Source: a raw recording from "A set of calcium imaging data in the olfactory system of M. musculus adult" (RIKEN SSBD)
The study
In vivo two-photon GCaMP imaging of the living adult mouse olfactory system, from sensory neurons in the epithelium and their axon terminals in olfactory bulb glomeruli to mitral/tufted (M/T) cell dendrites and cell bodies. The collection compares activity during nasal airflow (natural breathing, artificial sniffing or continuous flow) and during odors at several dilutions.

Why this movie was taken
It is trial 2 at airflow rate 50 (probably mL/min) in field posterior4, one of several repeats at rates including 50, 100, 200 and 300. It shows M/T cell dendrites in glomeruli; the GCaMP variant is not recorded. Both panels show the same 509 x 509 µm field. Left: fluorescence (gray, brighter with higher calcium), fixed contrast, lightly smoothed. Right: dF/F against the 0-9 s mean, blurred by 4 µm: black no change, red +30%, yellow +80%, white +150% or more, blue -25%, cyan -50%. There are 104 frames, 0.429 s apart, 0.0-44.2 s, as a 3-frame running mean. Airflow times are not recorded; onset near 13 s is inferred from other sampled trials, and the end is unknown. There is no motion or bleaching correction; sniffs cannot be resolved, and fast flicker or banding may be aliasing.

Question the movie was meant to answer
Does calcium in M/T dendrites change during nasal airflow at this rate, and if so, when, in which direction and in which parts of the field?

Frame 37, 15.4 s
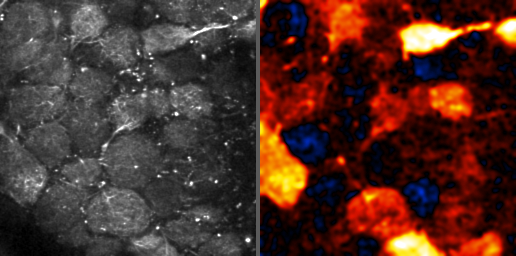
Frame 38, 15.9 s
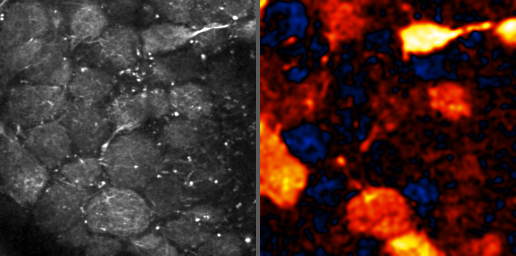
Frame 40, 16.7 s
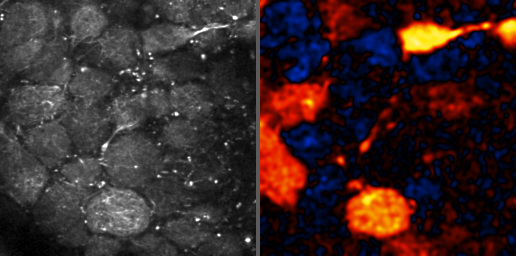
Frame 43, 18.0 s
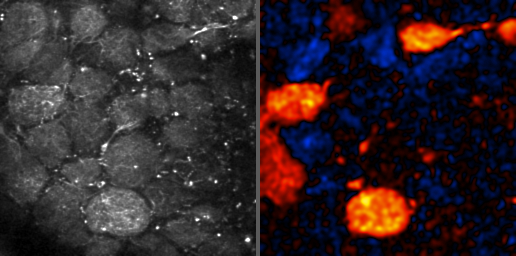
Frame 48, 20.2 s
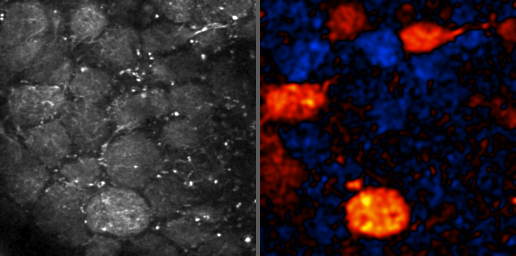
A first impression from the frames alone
After the probable airflow offset, several glomeruli suppressed during flow become the persistently raised ones. Frames: the diagonal glomerulus that stays raised by about 20% from about 27 s lies where the deficit below the upper-left corner reached about 12% at 18 s; the notes describe these separately. The glomerulus right of the large lower one, the one between the left-edge responders and the upper-left corner also go from low to raised, while the strongly driven upper-right and lower left-edge glomeruli are near baseline by 29-33 s. Inference: flow leaves a partly sign-inverted after-image in mitral/tufted (M/T) activity, through rebound, returning tonic input or lasting disinhibition. The inversion is imperfect: the top-edge glomerulus is raised in both phases, and the second bottom-edge one is raised late without clear earlier suppression.

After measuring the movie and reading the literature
Two dendrite clusters overshoot after airflow dims them
In one field of a mouse's olfactory bulb, two clusters of output-cell dendrites that dim while air flows through the nose end up brighter than before the flow in all six recordings checked, but most dimmed clusters do not do this reliably.

Mitral and tufted (M/T) cells collect sensory input in glomeruli. In this field nasal airflow drives some glomeruli and holds others below resting calcium. The first reader proposed that the field is left with a partly inverted after-image.

The tests that matter most come first. No no-flow recording, axon or glutamate imaging, or breathing trace exists here, so cause is untested. The reader's own test, a negative correlation between flow and late levels, is not met across 29 glomeruli (rho -0.29, p 0.13). It appears among 24 non-driven glomeruli (-0.49, p 0.014) but drops to -0.30 (p 0.15) with the last 4 s before flow as baseline, and to -0.25 after allowing for pre-flow trend and fluctuation. Trial by trial it reaches significance in 1 of 6.

What is seen is narrower. All four named glomeruli have negative means in flow and positive late means in 6 of 6 trials. Two, the diagonal and the one right of the large lower glomerulus, exceed their pre-flow maximum in 6 of 6; the other two do not do so reliably. Counted against all ten suppressed glomeruli, only these two are raised beyond 2 baseline SD in every 50-100 trial. Suppressed and neutral groups differ weakly (p 0.065). The diagonal glomerulus bursts before sinking.

Averaging or display cannot explain a 15-s sign change: in-plane position is equal in both windows and neighbours move oppositely. Focus was not measured.

A fast burst near 24 s occurs in other glomeruli; the sustained rise follows by 1-2 s and, in one 300 trial, later still. In that trial the upper left-edge glomerulus, driven at 50-100 with a late level near baseline, is suppressed and ends at +49%. But elevation is widespread at 300, and the strongly driven upper-right glomerulus also ends at +50%, so this is suggestive only.

I hold it about 65% likely that two glomeruli rebound because of flow. Drift remains a rival (about 15%): glomeruli with rising pre-flow signals tended to end higher. Breathing or state change is another (about 15%). The six trials share one field.

The record has no text, and the probable source, Iwata 2017, could not be read. The nearest paper I opened, PMC13066794, shows persistent inverted OFF patterns after odors in mouse M/T glomeruli; here angles exceed 90 degrees in 1 of 6 trials. Airflow as the stimulus is what is left as new. Offset time is inferred from the signals, and ambient odor is not excluded.

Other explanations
1. Slow drift or spontaneous state change of tonically active glomeruli, about 15%. For: pre-flow trend correlates with late level (rho 0.43, p 0.037); rho with the flow pattern is already -0.43 at 9-12 s; no no-flow control. Against: rise at 24-28 s in every trial; diagonal and right-lower exceed the pre-flow maximum in 6/6.
2. Breathing or animal state changing after flow, about 15%. No breathing trace; untestable. Against: only some glomeruli rise at 50-100.
3. Focus (z) shift, neuropil spill, bleaching or processing, about 5%. For: single plane, z untested; one of 24 puncta changed sign. Against: in-plane position is equal in both windows, neighbours move in opposite directions, borders follow glomeruli. A 3-frame running mean, light smoothing and fixed contrast cannot make a 15-s sign change; unsubtracted detector offset scales dF/F but does not reverse it.
4. Shared-baseline arithmetic: noise in a common F0 pushes flow and late values towards positive correlation, so it does not create the negative one; but the negative correlation loses significance with another baseline.
Within the rebound account, sensory-input rebound versus bulb circuit cannot be separated. PMC8059884 reports that suppressed M/T calcium nearly always comes with suppressed glutamate, which favours input suppression during stimulation but does not address overshoot.

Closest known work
Nearest, opened: PMC13066794 (Moss 2026), two-photon imaging of M/T glomerular dendrites in awake mice. Odor ON and OFF patterns are anticorrelated (median angle 124 degrees), inverted OFF responses persist, rebound excitation after suppression is stated and release of inhibition proposed. Same: compartment, direction, persistence. Differs: odor rather than airflow without added odor; population-wide inversion, whereas here raw ON-late angles are 76-97 degrees, above 90 in 1 of 6 trials. What is left as new: airflow as the stimulus, in two glomeruli of one field.
PMC3578271 (opened): odor-inhibited juxtaglomerular neurons, rebound firing above baseline in 4/7; 11% of glomerular regions INHIBITED, 2% OFF. Differs: odor, mostly interneurons.
PMC5457525 (opened): locust projection neurons active after odor are inhibited during it. Differs: insect, odor.
PMC3027679 (opened in passages): deodorized nasal airflow changes rat M/T spontaneous firing; no post-flow effect in the passages read.
PMC13116878 (opened in passages): basal glomerular activity depends on airflow; not post-flow dynamics.
PMC8059884 (opened in passages): suppression is usually present in glutamate input; no overshoot in the passages read.
PMC5719977 (opened in passages): no relevant rebound in those read.
Patterson 2013 PNAS 'odor afterimage': not opened, cited in PMC13066794.

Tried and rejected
Field-wide inversion, 8x8 pixel blocks: rho over all blocks -0.33 to +0.02. Blocks suppressed by more than 10% had higher late medians than neutral blocks in 6/6 trials (4.4-15.7 vs 1.8-5.6%), but driven blocks were raised too (2.3-5.3% at 50-100, 14.2% at 300).
Held-out test: suppressed set defined from the other trials, late mean 8.5-15.2 vs neutral 2.0-9.9%; one-sided p 0.009-0.31, below 0.05 in 2 of 6.
Per-trial correlation: all glomeruli, 0 of 6 below p 0.05; non-driven, 1 of 6.
Late map at 300 against 50-100: r only 0.09-0.47.
Change with rate: rho -0.26, p 0.17.
Fast OFF burst as the cause: no significant correlation with flow suppression (+0.29, p 0.18) or late level (+0.31, p 0.14); yet the first bottom-edge glomerulus shows suppression (-10%), burst and late elevation (+19%), so the two events can overlap.
For inversion: whole-flow mean (13-23 s) against late, all 29, rho -0.45, p 0.015, and early burst against late -0.38, p 0.043; these windows were added after the planned one and are not corrected for multiple tests.
Linear extrapolation of the pre-flow trend was unstable. Script a check failed; search a check was refused as over the limit.

